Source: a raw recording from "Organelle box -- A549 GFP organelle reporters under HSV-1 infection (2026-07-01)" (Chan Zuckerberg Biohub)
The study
Live A549 human lung adenocarcinoma cells, each well carrying one GFP-tagged organelle marker, are left uninfected or infected with mCherry-tagged herpes simplex virus 1 (MOI 3) and imaged by spinning-disk confocal every 3 h.

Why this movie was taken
It is one of 9 uninfected control fields for this marker, for comparison with 16 infected fields in well B2; it was not chosen for any event. Top left: GFP-tagged H2BC21, a chromatin marker, as the archive's maximum projection, which may not span the cells' whole depth. Top right: label-free phase, one plane. Bottom left: the virus's mCherry channel, one plane (it fills infected cells; no virus was added here). Bottom right: Hoechst (DNA), one plane. 0.351 µm per pixel. Seven frames: 0, 3, 6, 9, 12, 15 and 18 h after virus was added to the infected wells. Cells can move, divide or detach unseen between frames. Fluorescence has fixed contrast and gamma 0.7, and the brightest parts can saturate; bleaching, drift and focus are uncorrected. Fields of one well may overlap and are not independent replicates.

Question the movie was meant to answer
Without virus, what do the chromatin marker, Hoechst-stained nuclei, cell shape and mCherry channel look like over 18 h, and does anything change?

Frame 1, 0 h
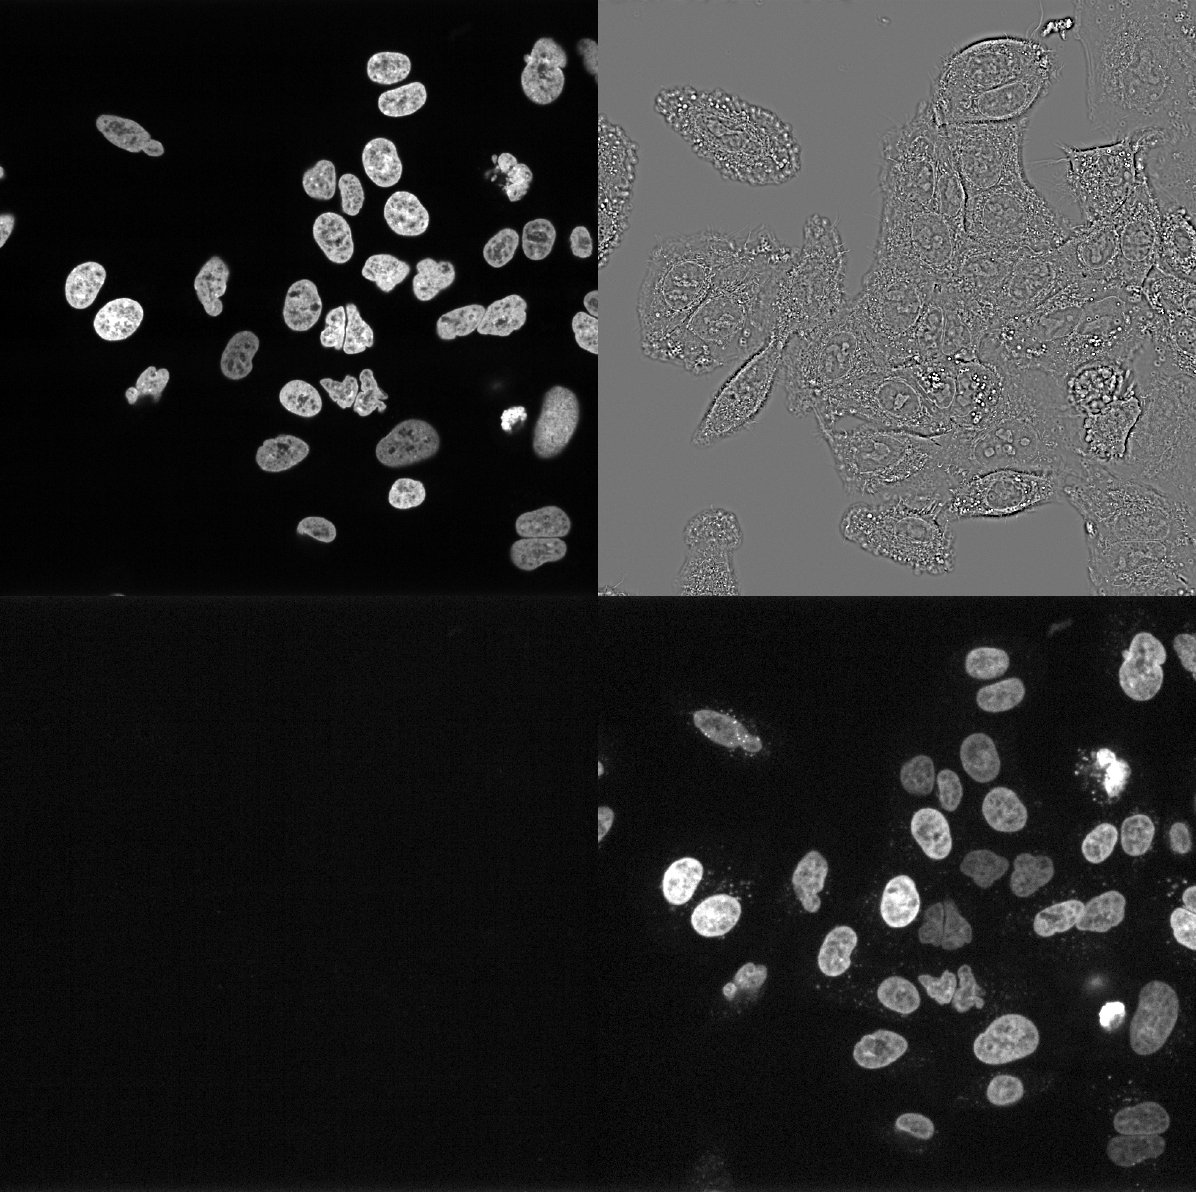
These A549 lung carcinoma cells package their DNA around histones, and GFP-tagged H2BC21, built into those nucleosomes, reports where chromatin lies and how tightly it is packed. In other work, HSV-1 builds replication compartments inside the nucleus and pushes host chromatin to the rim (PMC6832731), so these uninfected cells show how much nuclei vary and change without virus.

Most cells are in interphase. Chromatin fills their nuclei in a mottled pattern of dense and open domains, with dark gaps that match the nucleoli seen in phase, and no general collapse to the rim. The cells are spread in a patchy epithelial sheet, with open ground beside it. The population is already uneven: some nuclei are large and dim, while others are lobed, cleft or bear small buds, probably reflecting this line's chromosomal instability. Closely paired nuclei may be recent daughters or binucleate cells. H2B and Hoechst brightness do not rank nuclei identically, probably because expression and dye uptake differ between cells.

Two cells on one side of the sheet have very Hoechst-bright DNA. One has a lobed nucleus with scattered fragments, which suggests apoptosis or chromosomes missegregated in an earlier division. The other holds compact DNA, intense in H2B too, in a contracted cell pressed against a blebbing body with a faint, out-of-focus DNA mass. These could be the two halves of a cell late in division, or a dying cell. The mCherry channel is dark, as expected without virus.

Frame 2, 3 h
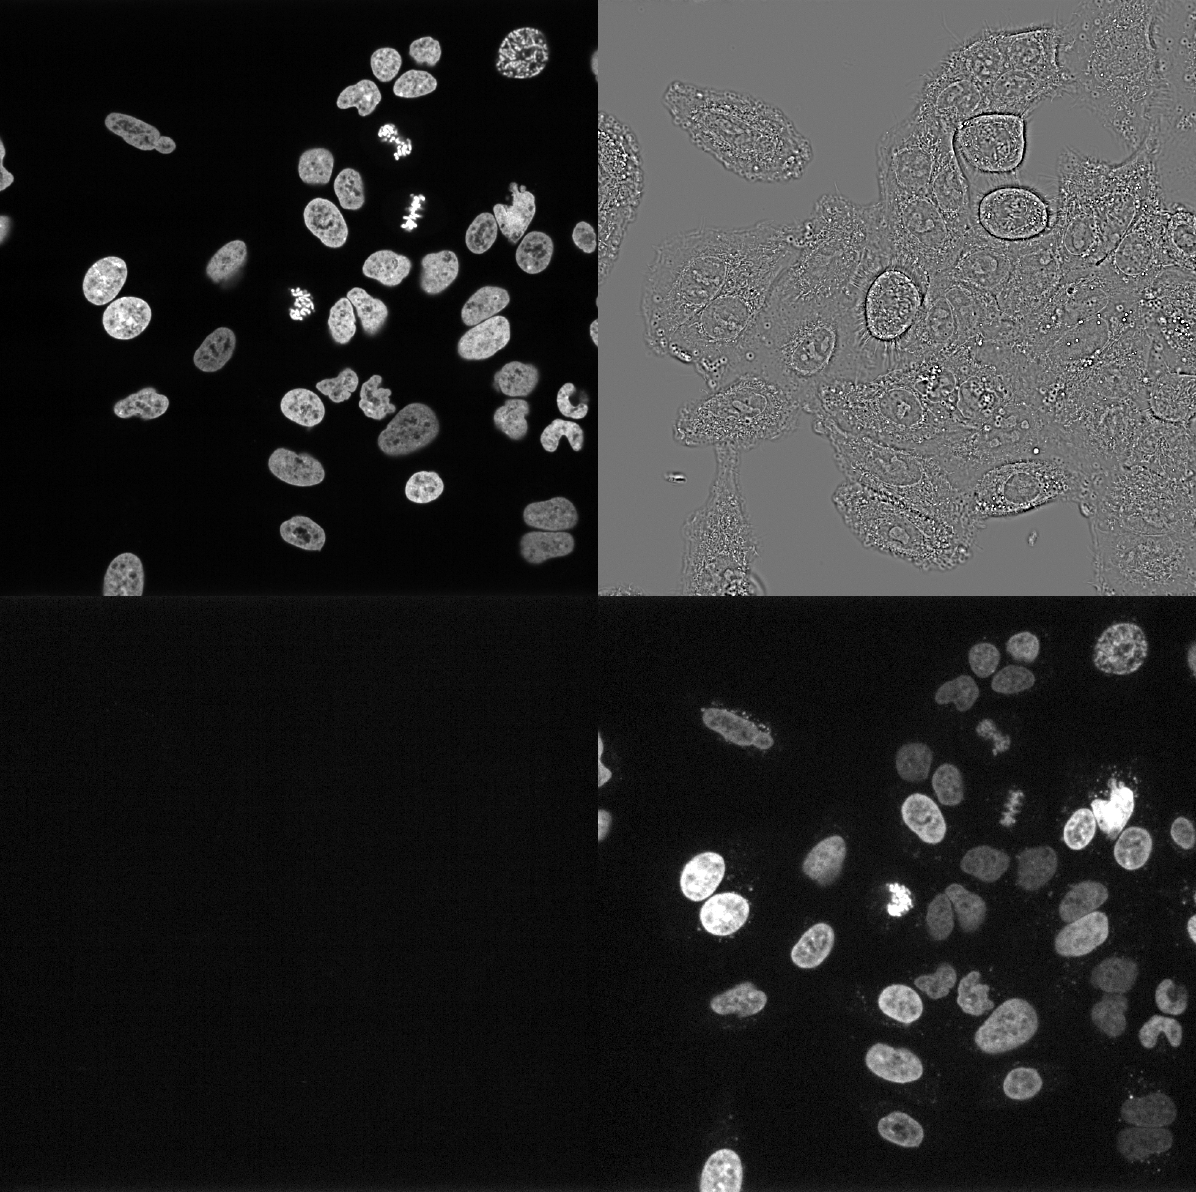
The sheet is actively proliferating, with several cells caught in mitosis. Three nuclei that were interphase at 0 h have probably given rise to the three sets of condensed chromosomes now near their places: one forms a plate seen edge-on, one a bent band, and one a cluster of separate chromosomes. Their H2B signal is intense because the same chromatin is packed into less volume. All three cells have rounded up, as mitotic cells do when cortical tension rises, and one keeps fine retraction fibers. Another large nucleus has threadlike chromatin, suggesting prophase.

Two further divisions probably ran wholly between frames at the sheet's tip, where four smaller nuclei, dimmer in Hoechst, now occupy the place of two.

Two close nuclear pairs, one horseshoe-shaped, now lie where the compact bright DNA and a large nucleus were. That favors the mitotic reading of the compact cell, although the lineages cannot be traced across 3 h. The fragmented nucleus I suspected of apoptosis is probably the budded, Hoechst-bright one now in a spread cell, so death looks less likely. The mCherry channel stays dark, so this chromatin remodeling is cell cycle, not virus.

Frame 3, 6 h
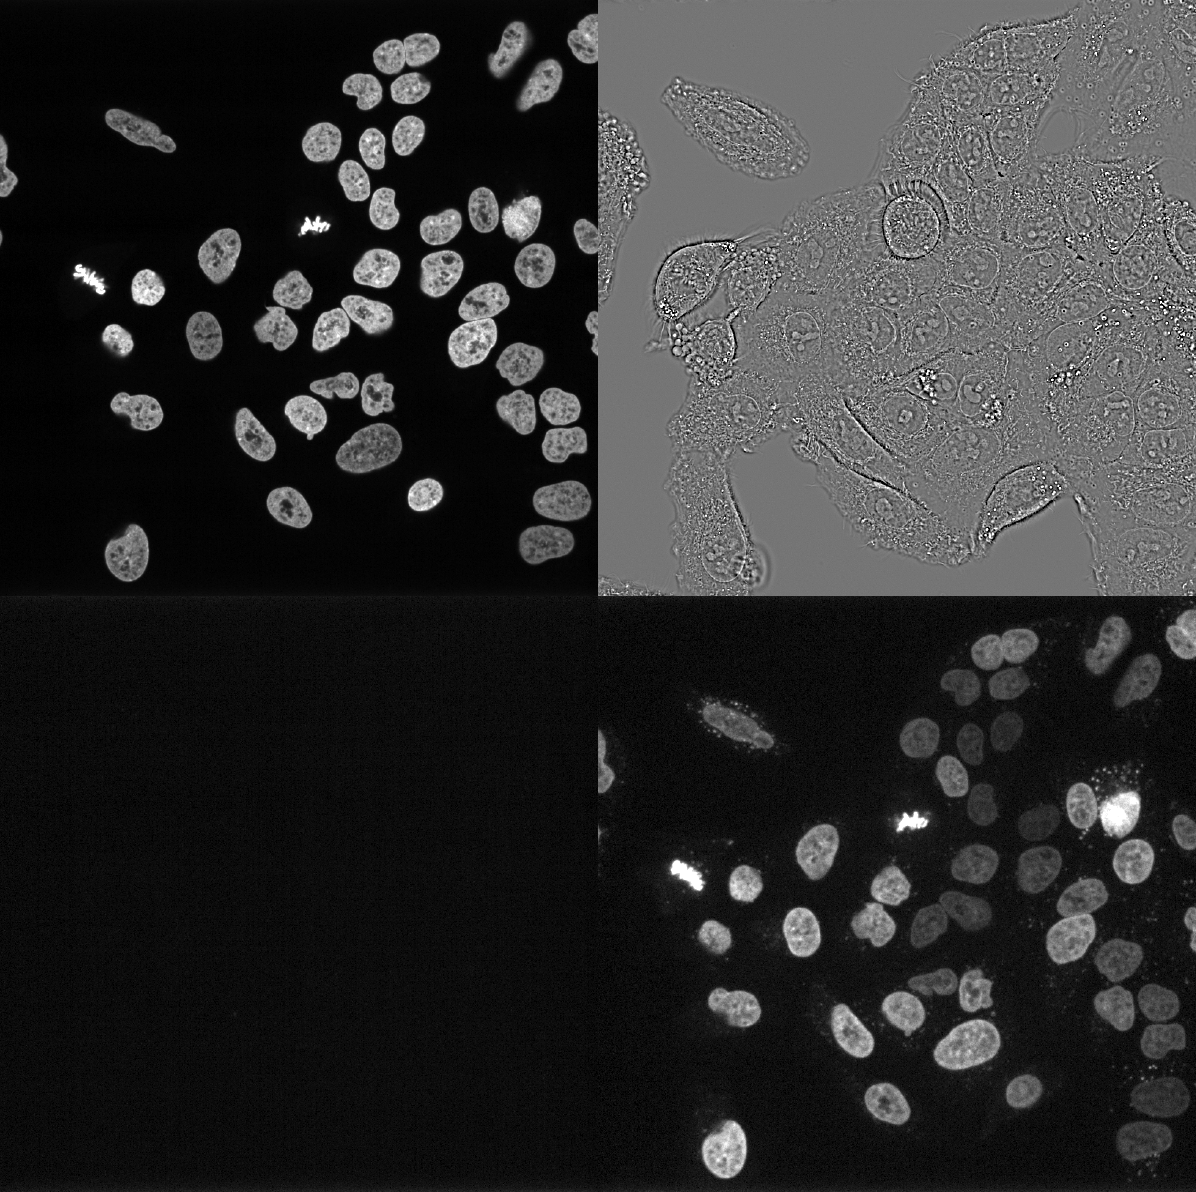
The cells have completed the divisions seen at 3 h, and others have entered mitosis. Each of the three condensed chromosome sets has given way to a probable pair of mottled interphase nuclei nearby, and the threadlike nucleus to two elongated ones, supporting prophase. In the three traced pairs, sisters resemble each other in Hoechst but are dimmer than their mothers were in interphase, at about a quarter to a half of the 0 h level, while most nuclei that did not divide dimmed less. Dye lost or diluted through mitosis could explain this, although focus in the single Hoechst plane may contribute. The daughters have flattened, and cells now cover most of the gap beside the two rounded mothers.

Two new plates of chromosomes mark mitotic cells, both rounded, one with a fringe of retraction fibers. The other sits beside two small, bright nuclei in compact cells where a matched pair lay at 3 h. Probably one partner just divided while the other is at metaphase, so these were separate cells, perhaps sisters still nearly in step, not one binucleate cell.

The horseshoe-shaped nucleus and its partner have filled out, consistent with early-G1 re-expansion. The budded, Hoechst-bright nucleus persists, rounder, further weakening the case for death. mCherry stays dark.

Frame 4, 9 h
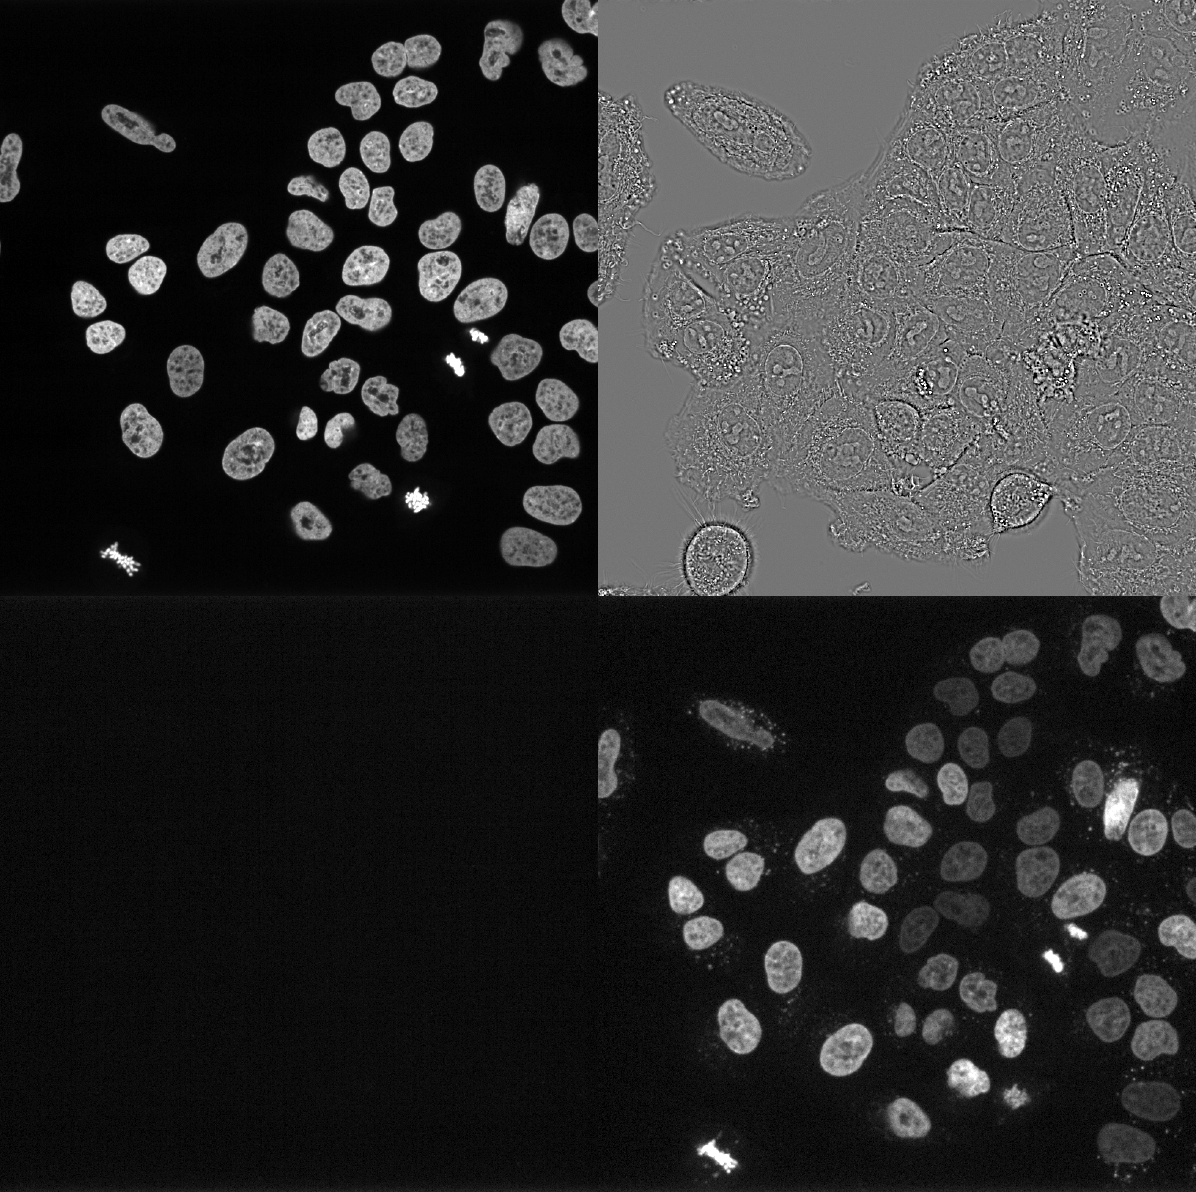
The sheet keeps cycling: both metaphase cells from 6 h have divided, and others have followed. At the free edge, four similar nuclei now sit where the plate and two small nuclei lay, supporting two mothers dividing slightly out of step. The other plate has given way to two interphase nuclei of unequal apparent size, probably its daughters.

At least two more divisions probably ran wholly between frames. The large nucleus with faint H2B but bright Hoechst is replaced by two smaller ones with the same combination, as inheritance predicts, and a budded nucleus by two small ones in still-rounded cells.

Three cells are now mitotic. The edge cell has rounded up with retraction fibers and a plate, and the contracted spindle-shaped cell's compact nucleus has become a chromosome cluster. Two dense, parallel bars in a blebbing cell suggest late anaphase or telophase, though apoptosis is not excluded. In the isolated elongated cell, the nuclear bud now hangs by a narrow neck. mCherry stays dark.

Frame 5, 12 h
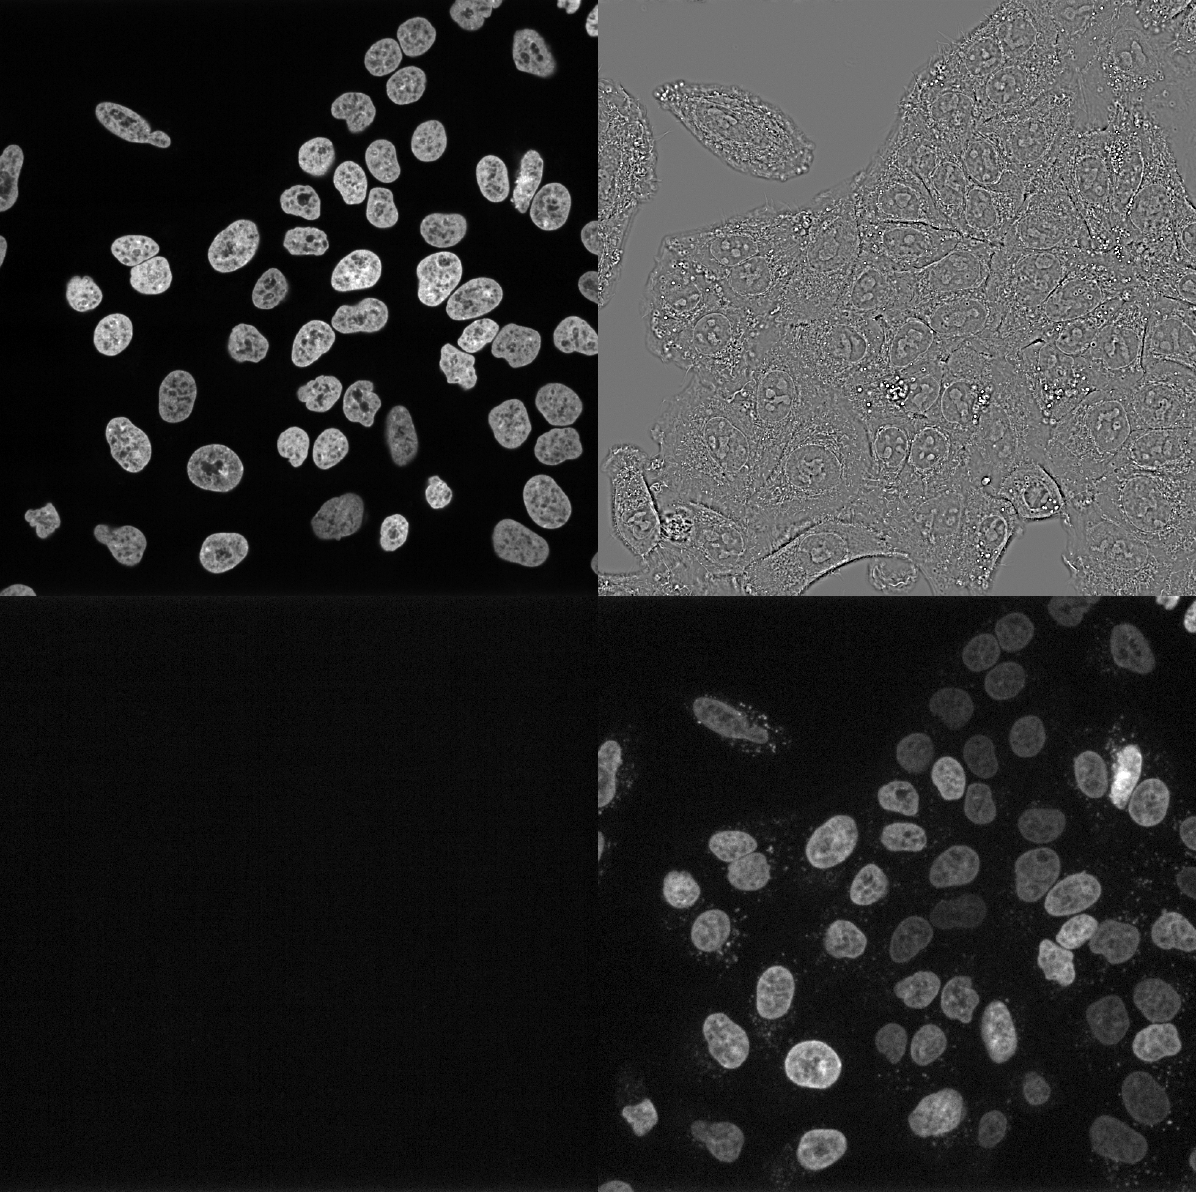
The cells have left mitosis, and no fully visible nucleus now holds condensed chromosomes. The blebbing cell's two parallel DNA bars have become two mottled nuclei, and its violent surface blebbing has largely calmed. That supports anaphase or telophase at 9 h and makes apoptosis unlikely. The chromosome cluster has given way to two small nuclei with similarly weak Hoechst, probably its daughters. The rounded edge cell has been replaced by spread cells. Its likely daughters have irregular nuclei, one budded, but similar neighbours leave that lineage uncertain.

Earlier daughters are further into interphase: the two small nuclei in still-rounded cells have enlarged as those cells flattened, and the pair with faint H2B but bright Hoechst has also expanded. Chromatin is probably decondensing as nuclear import swells the nuclei. Spread cells occupy more of the free edge, one probably having migrated along it.

The isolated cell keeps its nuclear bud, now on a broader neck, so it has not pinched off as a micronucleus. mCherry stays dark, and nuclei show no general collapse of chromatin to the rim.

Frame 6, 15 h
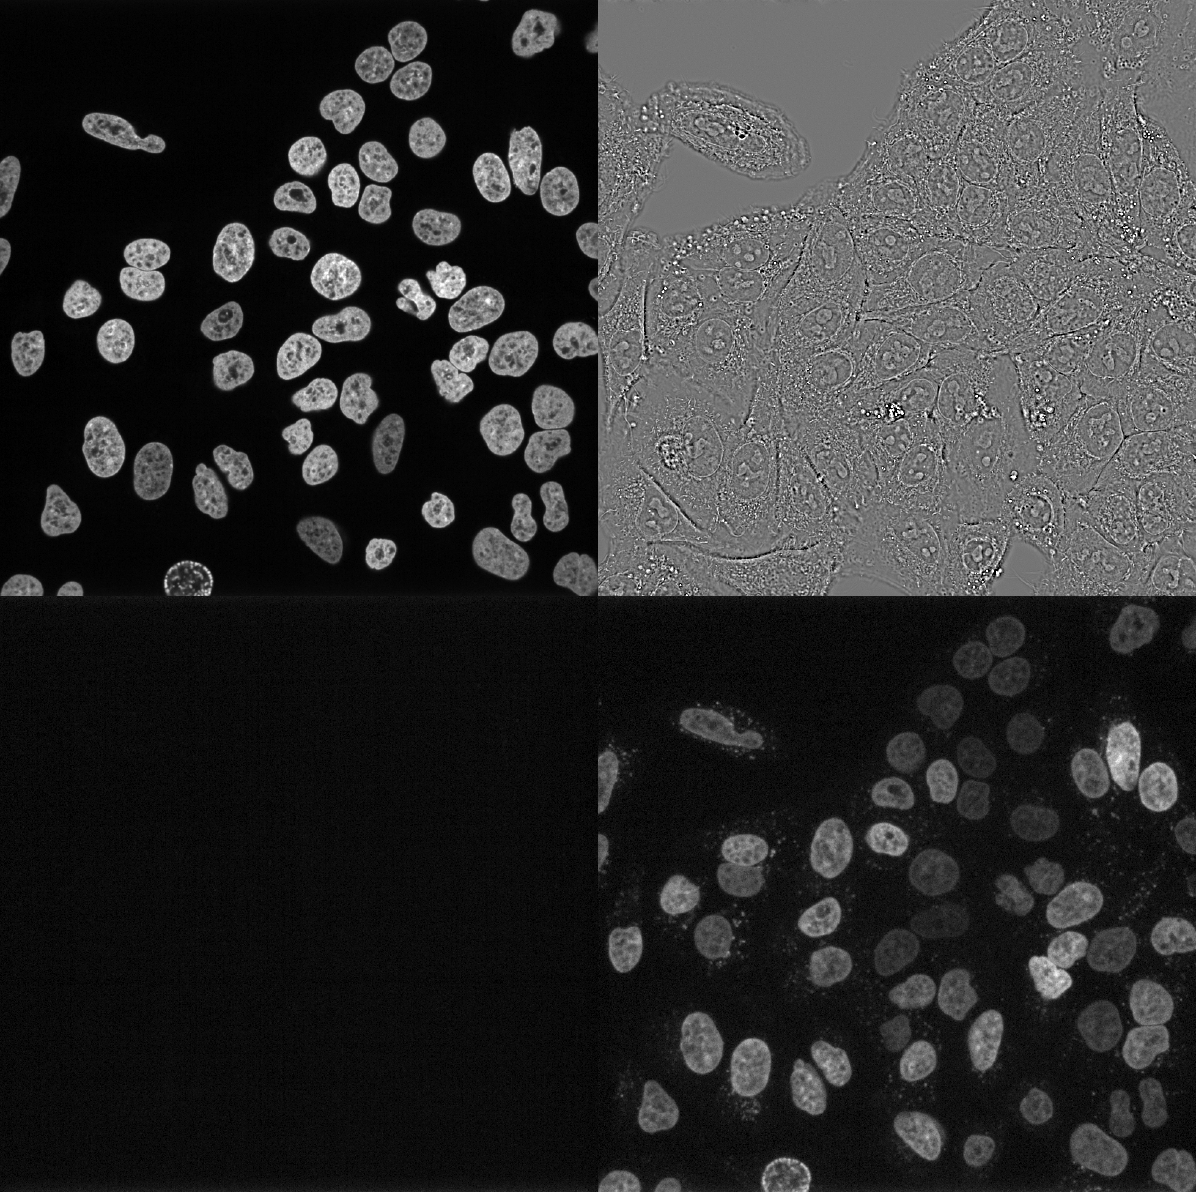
The sheet is still dividing and closing its open ground. At least three divisions probably ran wholly between frames: a large central nucleus has given way to two small, deeply lobed ones, another to a dumbbell-shaped pair, and a Hoechst-bright one to two dimmer elongated nuclei. Such shapes fit chromatin still re-expanding after mitosis, when new envelopes seal around an uneven chromosome mass.

At the lower edge, one nucleus now holds condensed chromatin as dots lining its rim and scattered through a dark interior, in both H2B and Hoechst. This is probably prophase, with condensing chromosomes against the envelope, though early apoptosis is possible. It matters for the comparison: an uninfected nucleus can also show chromatin at the rim.

The narrow, very Hoechst-bright nucleus has broadened and regained a mottled texture, which again argues against death. Spread cells have bridged much of the gap on the sheet's flank, and the isolated cell, its nuclear bud still attached, now touches neighbours. mCherry stays dark.

